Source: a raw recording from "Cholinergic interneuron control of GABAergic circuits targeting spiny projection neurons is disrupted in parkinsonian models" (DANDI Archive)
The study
The authors compare striatal circuits in healthy and Parkinson's-model mice, asking how cholinergic interneurons, which release acetylcholine, act on GABAergic interneurons that regulate spiny projection neurons.

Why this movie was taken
It is one of many repeated trials made to measure electrically evoked acetylcholine release in control and Parkinson's-model mice. This is a model mouse (male C57BL/6; keywords list dopamine depletion), mouse 1, slice 4, field 5, trial 1. A live 280 µm sagittal slice was imaged by two-photon microscopy with GRAB-ACh3.0, a membrane sensor that brightens when it binds extracellular acetylcholine. The session label suggests no drug, but the trials table was not seen. Left: fluorescence, fixed contrast. Right: dF/F against the 3 s before the pulse, black -20%, white +150%. The disc is 50 µm across; black corners and central dot are unscanned. 190 frames, about 0.05 s apart, cover 0 to 9.71 s. One pulse is logged at 4.95 s, from a bipolar electrode outside the field. Three-frame smoothing blurs timing slightly; spatial smoothing, stronger on the right, blurs fine detail; flicker is photon noise. Motion and bleaching are uncorrected. No structures are identified.

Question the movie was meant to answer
Does the sensor signal change around the single pulse and, if so, when, where, by how much and for how long?

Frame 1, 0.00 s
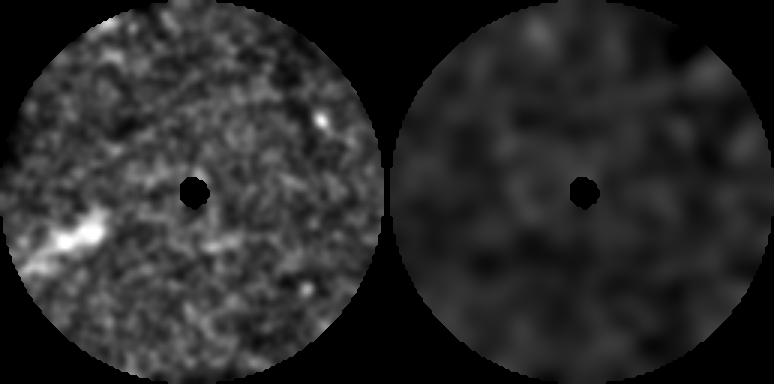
This slice of striatum, the input nucleus of the basal ganglia, still contains the dense axon arbors of cholinergic interneurons. These cells are only a small percentage of striatal neurons, yet they supply most of its acetylcholine. In slices many fire spontaneously; their varicosities release acetylcholine, and acetylcholinesterase quickly breaks it down. GRAB-ACh3.0, built on a muscarinic receptor, sits in cell membranes and brightens when it binds the transmitter, so it reports the balance of release, diffusion and breakdown, not spiking itself. Dopamine normally restrains these interneurons through D2 receptors, and muscarinic autoreceptors limit their own release; dopamine loss may shift that control. A single electrical pulse will ask how much acetylcholine the local axons can release together.

For now the tissue is at rest, almost 5 s before the pulse. Sensor-bearing membrane fills the field as a fine mesh, probably neuropil, with a bright elongated structure near one edge that could be a process or a cell rich in sensor, though autofluorescence could also contribute. That brightness does not mark a release site. Relative to the later pre-pulse baseline, fluorescence averages about 4% higher, with weak patches that photon noise could explain. Tonic acetylcholine may be present, but a baseline-normalized signal cannot show its level.

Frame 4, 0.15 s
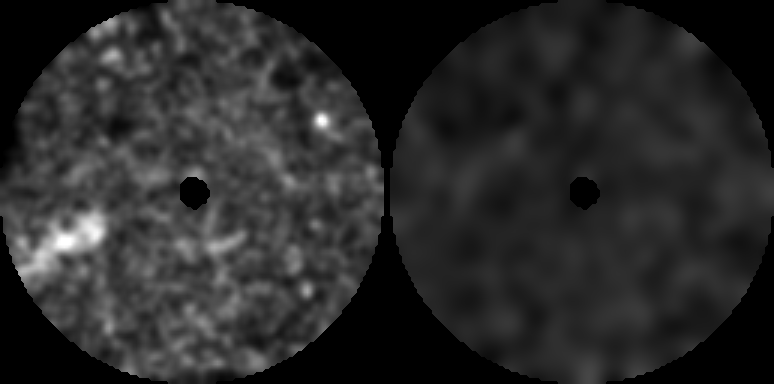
Acetylcholine around these membranes stays at its resting balance: over 0.15 s GRAB-ACh3.0 shows no rise or fall that holds its place from one frame to the next. The weak patches seen at the start have faded or shifted at random, which supports reading them as photon noise rather than local release. The sensor-rich process and the small bright spots keep their positions, so the tissue is steady enough for later changes to be compared with this baseline.

A flat signal does not mean the cholinergic interneurons are silent. In other slice recordings many fire at a few spikes per second, so a window this short could easily fall between spikes of a nearby cell. Release from single varicosities, cleared quickly by acetylcholinesterase, could also be too small or too local to stand out here. What the quiet does show is that no large, synchronized release is under way before the pulse.

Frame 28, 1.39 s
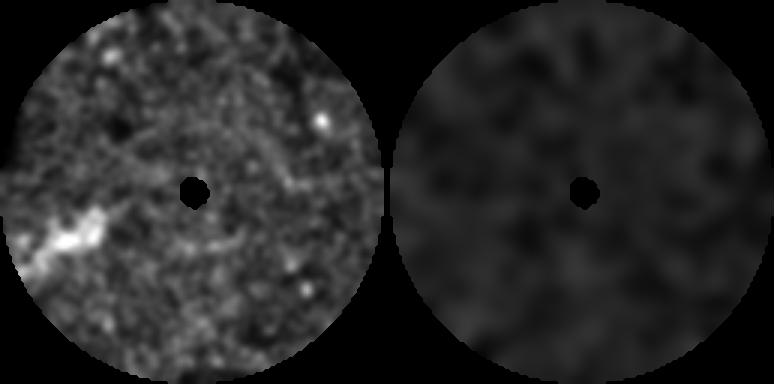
Resting acetylcholine gives no sign of a synchronized release for another 1.2 s: no local rise or fall in GRAB-ACh3.0 keeps its place between the sampled moments. Faint patches come and go in different spots, as photon noise would.

This longer quiet says more than the first 0.15 s did. Cholinergic interneurons firing at a few spikes per second, as in other slices, should have fired several times by now, so a gap between spikes no longer easily explains the flat signal. More likely, spontaneous release here is weak, or many overlapping axons release out of step and their small contributions blend into a steady tone; the local axons may also be nearly silent. This trial cannot separate these.

Under the flicker, the whole field loses about 3% of its brightness. Control and Parkinson's-model recordings from the same study show a similar slow decline before their pulse, so bleaching is the likely cause, although a slow fall in tonic acetylcholine is not excluded.

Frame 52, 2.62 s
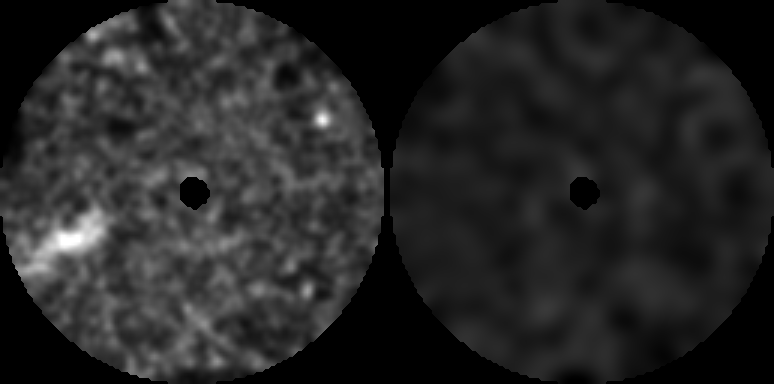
Acetylcholine stays at its resting balance, with no rise or fall in GRAB-ACh3.0 that spreads through the neuropil or holds its place. One small patch brightens by about 20% around 1.80 s, well away from the sensor-rich process, and is gone by 2.00 s. It rises and falls over just three frames, which is what the smoothing makes of one noisy scan. In other recordings of this study the sensor takes about 0.2 s to lose half of an evoked rise, so real release here should have lasted longer. Photon noise is the simpler explanation, though very weak release from a few varicosities cannot be excluded.

From about 1.95 s these frames belong to the 3 s baseline itself, so an average near zero is now partly built in. The useful evidence is the lack of any sustained fluctuation: no synchronized burst from cholinergic axons is contaminating the reference so far. The sensor-rich process and bright spots also stay in place, so tissue drift remains small.

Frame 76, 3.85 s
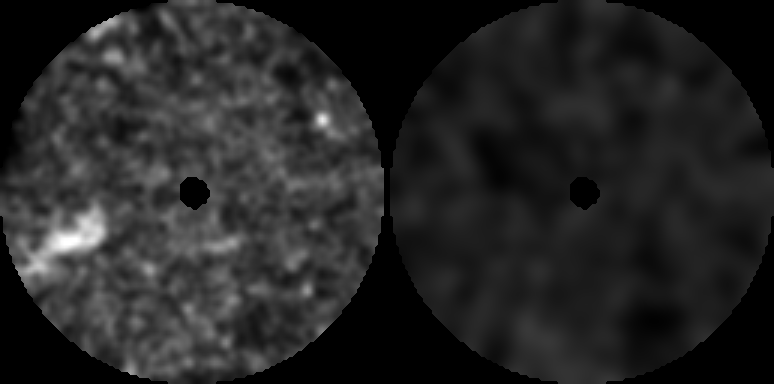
Acetylcholine around these membranes still holds its resting balance about 1.1 s before the pulse, and GRAB-ACh3.0 shows no change that spreads or lasts. A small patch of neuropil dims at 3.85 s but was not dim at 3.65 s. A real local fall would need release to pause while acetylcholinesterase cleared the transmitter and the sensor let go of it, so one brief, isolated dip is more likely photon noise. The sensor-rich process keeps its place and brightness, which argues against drift or marked bleaching.

This quiet also matters for the coming pulse. A large recent release could leave the axons short of ready vesicles or held back by muscarinic autoreceptors, and none has occurred for almost 4 s, so they are probably free of such depression. The autoreceptor brake may be weak anyway: M4 autoreceptors on cholinergic interneurons are reported to be reduced after dopamine loss [PMC11578179]. Weak tonic release could still engage what remains of it unseen.

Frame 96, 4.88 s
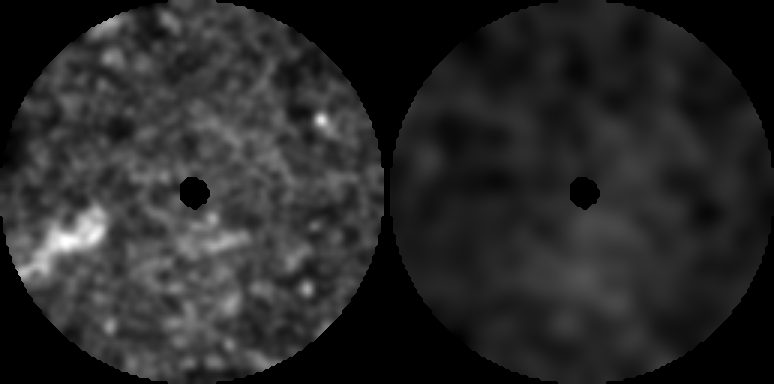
Acetylcholine stays at its resting balance through 4.83 s, and the first trace of the evoked response appears at 4.88 s. GRAB-ACh3.0 brightens in a broad zone of neuropil below the centre, extending weakly toward the upper right and reaching roughly 20-30% above baseline at its strongest. It is wider and more coherent than the earlier flicker, and the raw fluorescence there also looks slightly brighter.

This comes about 0.07 s before the logged pulse, but it is probably not release that anticipates it. The three-frame smoothing mixes in part of the next scan, during which the pulse was given. The brightening is strongest near the centre and absent at the rim, and the centre also brightens first in three other recordings of this study, two of them from controls. That fits a scan that reaches the centre last, after the pulse, better than chance spontaneous release, which should not repeat at the same time and place. The sensor-rich process keeps its place, so a shift of the tissue is unlikely.

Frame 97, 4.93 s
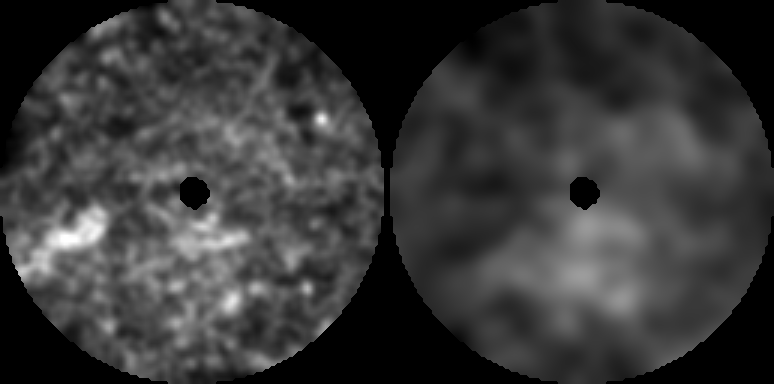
Cholinergic axons are now very probably releasing acetylcholine together. GRAB-ACh3.0 has stayed bright and strengthened within 0.05 s, growing in the same neuropil that brightened faintly at 4.88 s. The strongest patches, below the centre, climb from about 30% to roughly 80% above baseline, and a weaker rise spreads toward the upper right; the upper edge and much of the left side change less. This persistence argues against photon noise, and the sensor-rich process keeps its place, so tissue motion is unlikely.

The frame is labelled 0.02 s before the logged pulse, but the pulse falls within this scan and smoothing mixes in the next one, so this is the onset of the evoked response. The pulse probably drives spikes in many axons, opening calcium channels and fusing vesicles at scattered varicosities. Near the centre the mean rise is about 40%, against about 11% at the rim. Because other recordings of this study, controls included, show the same centre-first order, this gradient mostly reflects when each part was scanned, not transmitter spreading outward. Differences between areas equally far from the centre, such as the strong lower and weak upper neuropil, need a biological cause.

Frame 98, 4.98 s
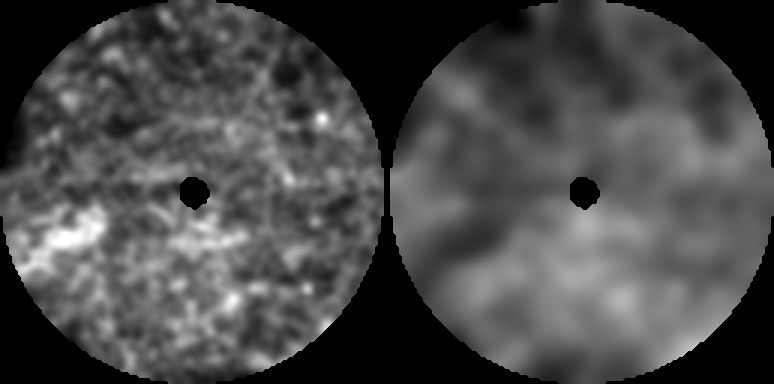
Acetylcholine is now raised across most of this neuropil, just after the logged pulse, as expected if one stimulus recruits many cholinergic axons together. In 0.05 s GRAB-ACh3.0 catches up on the left and right sides and the lower right edge. The strongest patches reach roughly 100% above baseline, and about half the field sits at 30-60%. The top of the field stays lower, at about 20%.

Areas near the rim that barely changed at 4.93 s now match the centre, so the earlier outward order was mainly the order of scanning. Release from varicosities scattered through the field explains so wide a rise better than diffusion from one spot, because acetylcholinesterase usually limits spread.

The sensor-rich process stays in place but rises only about 20%. Its resting light is more than twice that of its surroundings, and the light it adds is not far short of what the neuropil beside it adds. So its low relative response need not mean weak local release: extra light that cannot respond, from sensor inside a cell or from autofluorescence, probably dilutes an ordinary membrane signal.

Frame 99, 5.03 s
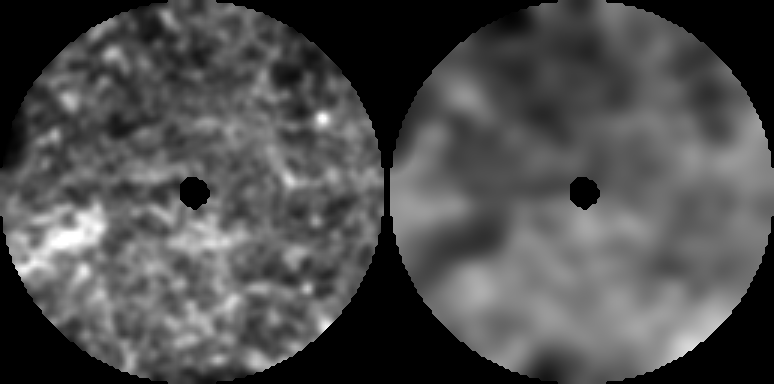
Acetylcholine release from the pulse now seems largely complete, and the response is about at its peak some 0.08 s after the logged stimulus. GRAB-ACh3.0 gains only about 5 percentage points on average, after gains of about 20 in each of the two previous steps. It brightens further along the lower right edge, to roughly 120% above baseline at its brightest point, and in patches on the left, while a strong patch below the centre already eases slightly. Much of the lower neuropil sits near 50-80%. Vesicle fusion after one spike usually lasts only milliseconds, so the sensor is probably still holding transmitter while acetylcholinesterase removes it.

Smoothing should no longer mix in pre-pulse scans, yet the upper neuropil averages less than half the rise of the lower neuropil, even where its resting sensor light is similar. Scan timing therefore explains that difference poorly. Faster clearance is also a weak candidate, because slowing acetylcholinesterase left this sensor's single-pulse peak unchanged in other striatal slices [PMC13449880]. Fewer active varicosities, less recruited axons or less responsive membrane are better ones. The sensor-rich process also stays a low-response zone, consistent with unresponsive light diluting its signal.

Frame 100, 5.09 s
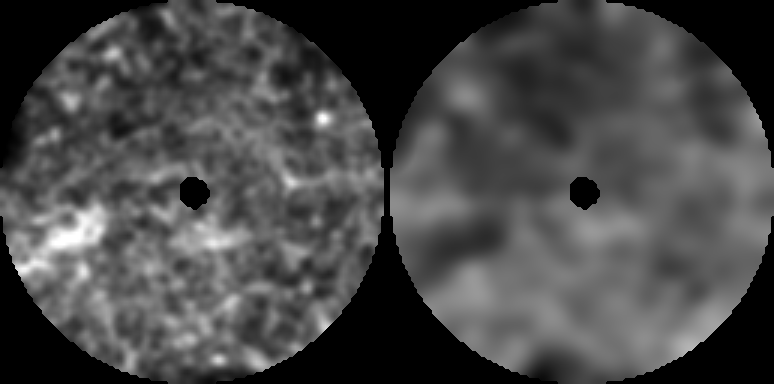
Acetylcholine clearance now seems to outpace any remaining release: about 0.14 s after the logged pulse, the response has begun to fall. GRAB-ACh3.0 dims across most of the neuropil together, with the lower right edge dropping from about 110-120% to roughly 90% above baseline at its brightest and much of the lower neuropil settling near 40-60%. The response therefore peaked around 5.03 s or just before. Dimming this widespread is hard to explain by photon noise, though one step cannot define a decay rate.

Acetylcholinesterase is probably removing free transmitter, while the sensor dims more slowly as it lets acetylcholine go; the visible decay can outlast the transmitter itself. The patches just below the centre hold up better, and the upper neuropil and sensor-rich process remain weak. Because this pattern persists as the signal falls, it probably reflects local differences in release or in responsive sensor.

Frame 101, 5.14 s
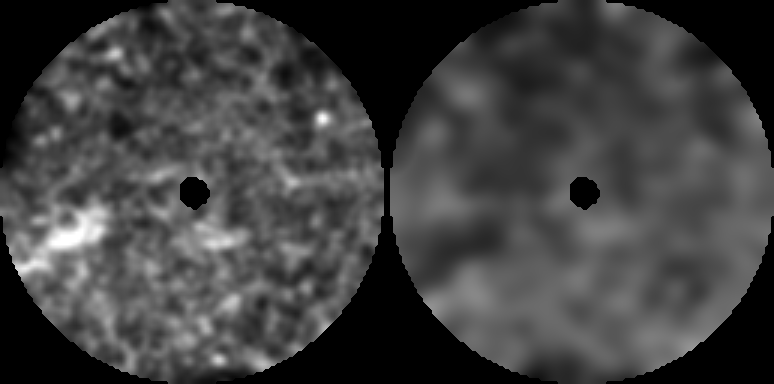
Acetylcholine clearance continues about 0.19 s after the logged pulse, and no second wave of release interrupts it. GRAB-ACh3.0 dims again across most of the neuropil: the lower right edge falls from roughly 90% to 70% above baseline, and much of the lower neuropil now sits near 35-50%. Two successive drops over so wide an area make a real decay more convincing than one step did.

The patches just below the centre, which had held up better, now dim too, to about 60%. That argues against prolonged release there. They remain brighter than the neuropil around them, so they probably started higher and are losing signal along with the rest.

Transmitter breakdown by acetylcholinesterase and unbinding from the sensor both shape this fall, and fluorescence alone cannot separate them. The tissue is still well above its resting balance, while the upper neuropil and sensor-rich process stay weak.

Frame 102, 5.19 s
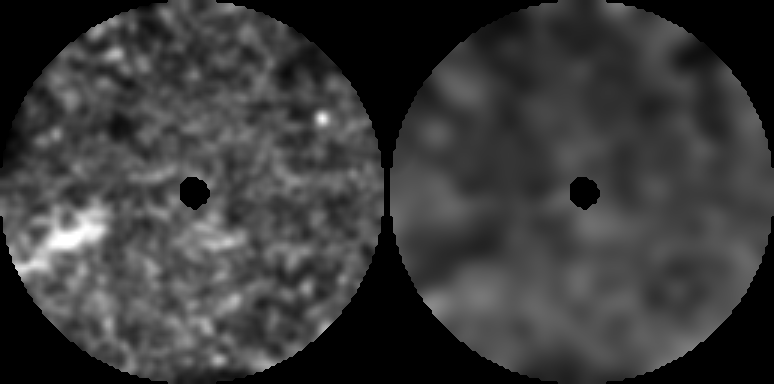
The neuropil keeps returning toward its resting acetylcholine balance about 0.24 s after the logged pulse. GRAB-ACh3.0 dims for a third step in a row: much of the lower neuropil falls to roughly 25-40% above baseline, the patches just below the centre and the lower right edge to about 35-50%, while the lower left edge stays highest, in places above 55%. Most areas lose only about 10 percentage points, less than the lower right edge lost in earlier steps. A shrinking step is expected when bound sensor releases acetylcholine in proportion to how much remains.

A roughly 10 µm zone toward the lower right is weaker than its surroundings in both frames, by about 10 percentage points. It has no deficit in resting sensor light, which argues against a sensor-poor cell body, and it matched its surroundings at the peak. Slightly faster local clearance or noise shared between smoothed frames could explain it. No renewed release appears.

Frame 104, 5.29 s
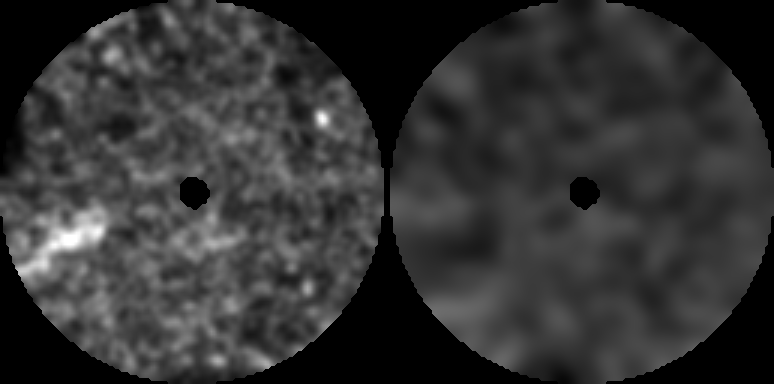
Acetylcholine clearance has brought this neuropil most of the way back to its resting balance about 0.34 s after the logged pulse. GRAB-ACh3.0 dims through both steps, leaving much of the lower neuropil at roughly 15-30% above baseline, against 50-80% near the peak. Regional differences shrink too: the patches just below the centre and the lower right edge now barely stand out, and the weaker zone toward the lower right has merged with its surroundings. The lower left edge is the exception, still around 30-50%. The sensor-rich process sits about 7% above baseline.

The response lost half its height in about 0.2 s and two-thirds by now, with no sign of sustained release, as expected after one brief volley of spikes. Acetylcholinesterase probably sets much of this pace: an inhibitor of the enzyme lengthened the half-life of this sensor's evoked signal in other striatal slices [PMC13449880]. The sensor therefore follows clearance at least partly, although its own unbinding must also shape the fall.

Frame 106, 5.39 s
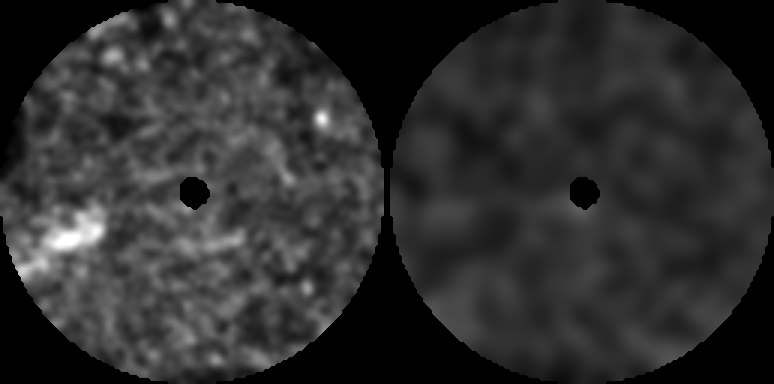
The neuropil is now close to its resting acetylcholine balance, about 0.44 s after the logged pulse, and the return is slowing. GRAB-ACh3.0 loses only about 6 percentage points on average over these 0.1 s, leaving most of the field at roughly 5-15% above baseline. The lower left edge, the brightest area at 5.29 s, still averages about 18%, with parts near 30%. That excess is several times the resting flicker of the same area, so it is probably a real, slower local tail.

A slowing approach to baseline fits clearance without renewed release. Acetylcholinesterase has probably removed most of the evoked transmitter, so the faint remainder may be sensor still letting go of acetylcholine, or a little transmitter lingering between membranes. The sensor-rich process keeps its place, so tissue movement is unlikely to explain the fall. In other work, one spike in a cholinergic interneuron can make its neighbours pause [PMC7547109]; if these cells do and their tonic release is appreciable, the signal could dip below baseline, but no such dip is evident yet.

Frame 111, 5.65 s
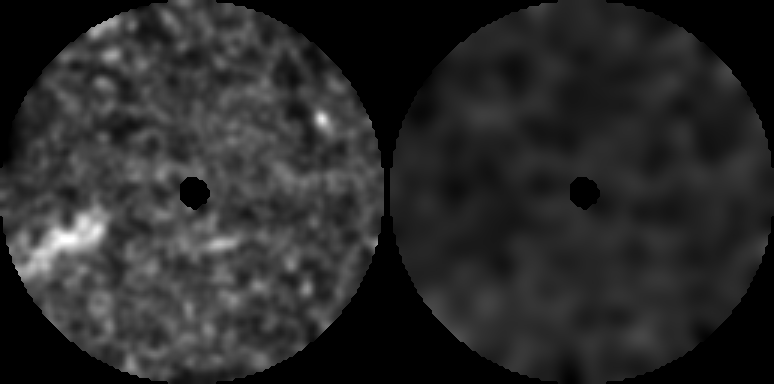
Acetylcholine around these membranes is nearly back to its resting balance about 0.70 s after the logged pulse, with a small excess left. GRAB-ACh3.0 falls gradually over 0.26 s, from roughly 5-15% above baseline to about 0-10%, with a field average near 4%. Shifting patches like the pre-pulse flicker now hide most of it, but the average stays above the roughly 1% by which it wandered before the pulse.

The remainder is uneven. The lower left edge holds near 17-20% until about 5.60 s and still averages about 12% at 5.65 s, and the neuropil just below the centre is about 8% above baseline. The tail outlasts the three-frame smoothing. Slower local clearance or lingering bound sensor could explain it; a little late release is not excluded.

No broad dip below baseline appears. If the interneurons paused after the pulse, tonic acetylcholine here was too low, or the remaining tail too large, for the sensor to show it.

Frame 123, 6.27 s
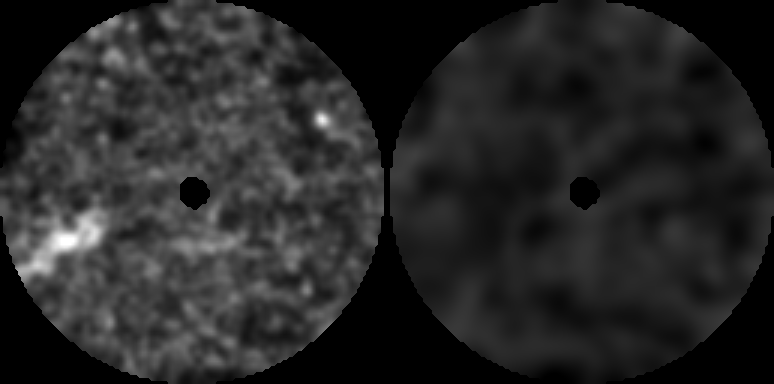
Acetylcholine has almost settled by about 1.3 s after the logged pulse, but a faint excess lingers. GRAB-ACh3.0 averages about 2-4% above baseline for most of this interval, although before the pulse the field was slowly losing brightness. The excess is clearest in the lower neuropil: the lower left edge stays about 5-9% up and the area just below the centre about 7-10%, while the top is within about 3%. Those areas also rose strongly after the pulse, so a slow remainder of the evoked response fits better than noise, which shifts from place to place. Sensor still letting go of acetylcholine, or transmitter lingering between membranes, could sustain it; weak continued release is possible.

The varicosities show no second synchronized release. In other work, cholinergic interneuron pauses often last 200-300 ms [PMC8878708] and can end in increased firing [PMC7547109]; neither a broad dip nor a later surge appears here. These cells may not have paused, their tonic release may be too weak to register, or the tail may hide the dip. The dark patches at 6.27 s are isolated and look like noise.

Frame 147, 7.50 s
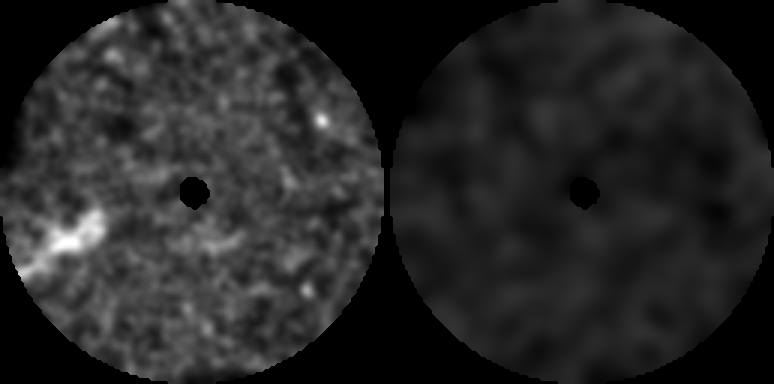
The last of the evoked acetylcholine signal fades between about 1.3 and 2.55 s after the logged pulse. GRAB-ACh3.0 averages about 2.5% above baseline near 6.4 s and under 1% from about 6.6 s on. The lower left neuropil lags, still about 10% up at 6.3-6.5 s and about 5% near 7 s, before it too merges with the flicker. Slow unbinding from the sensor or slow local clearance is the simplest reading; a little asynchronous release there is possible. Elsewhere faint patches change place as they did before stimulation.

No second synchronized release occurs, and no undershoot follows. The single pulse therefore raised acetylcholine strongly for a fraction of a second and left at most a faint local tail for some 2 s, with no lasting change in tone. That does not mean the axons have fully recovered: vesicle supply or autoreceptor control could still be altered, and only a second pulse would test that. The sensor-rich process keeps its place, so tissue drift is unlikely to be masking a slow change.

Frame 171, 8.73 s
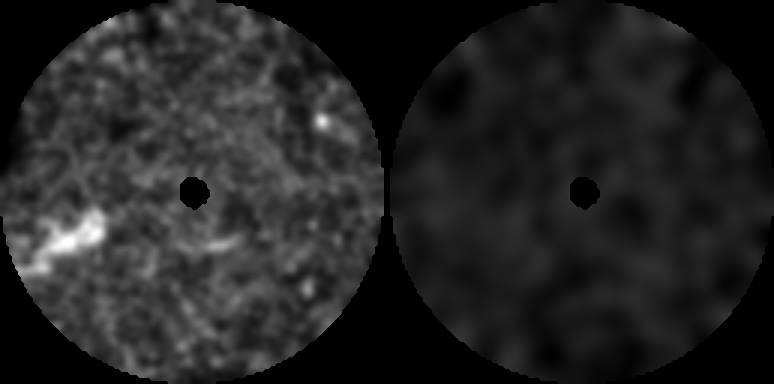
Acetylcholine remains at its resting balance out to about 3.8 s after the logged pulse. No brightening or dimming of GRAB-ACh3.0 spreads suddenly through the neuropil or holds its place, so the cholinergic axons did not fire together again; small, asynchronous release remains possible. The field average slips slowly from about 1% above baseline to about 2% below. The same slow loss ran before the pulse and appears in control and other model recordings of the study, so bleaching is likelier than an undershoot caused by paused interneurons.

The dark patches at 8.73 s are absent at 8.53 s. The one toward the upper right overlies sensor-poor tissue, where photon noise weighs more, so a local loss of acetylcholine is unlikely.

The pulse has thus produced one main transient lasting roughly 0.7 s, a faint tail, and then quiet. Whether dopamine loss altered its size or decay cannot be judged from one trial.

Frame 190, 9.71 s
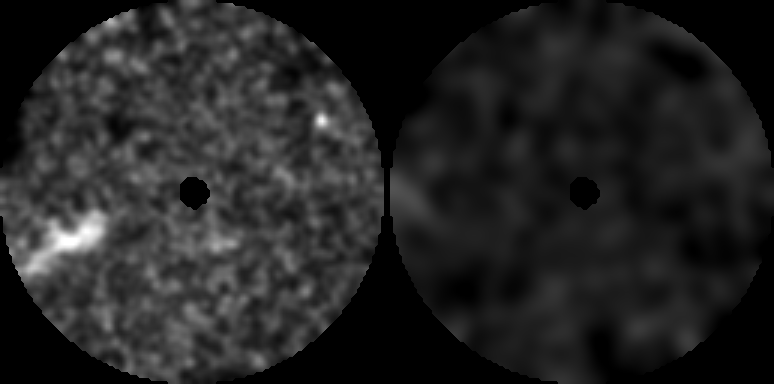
Acetylcholine stays at its resting balance to the end of the recording, about 4.8 s after the logged pulse. GRAB-ACh3.0 shows no sudden rise or fall that spreads through the neuropil, and through 9.56 s its faint patches keep changing place. The average ends about 2-3% below baseline, in line with the slow bleaching seen throughout.

At 9.71 s a small patch beside the sensor-rich process reaches roughly 30% above baseline. Local release from a few varicosities is possible, but the patch was absent at 9.56 s and no later frame can test whether it lasts. The whole last frame also looks grainier, probably because smoothing has fewer scans to average there, so noise is likelier.

In this trial, then, one pulse probably drove many cholinergic axons to release together: the signal rose within about 0.1 s to about 48% on average, 50-80% in much of the lower neuropil and about 120% at one edge. It lost half its height in about 0.2 s, most of the rest by 0.7 s, and left a faint tail for another 1-2 s. No comparable second release was seen. Probably acetylcholinesterase ended the signal, with sensor unbinding shaping its visible tail.

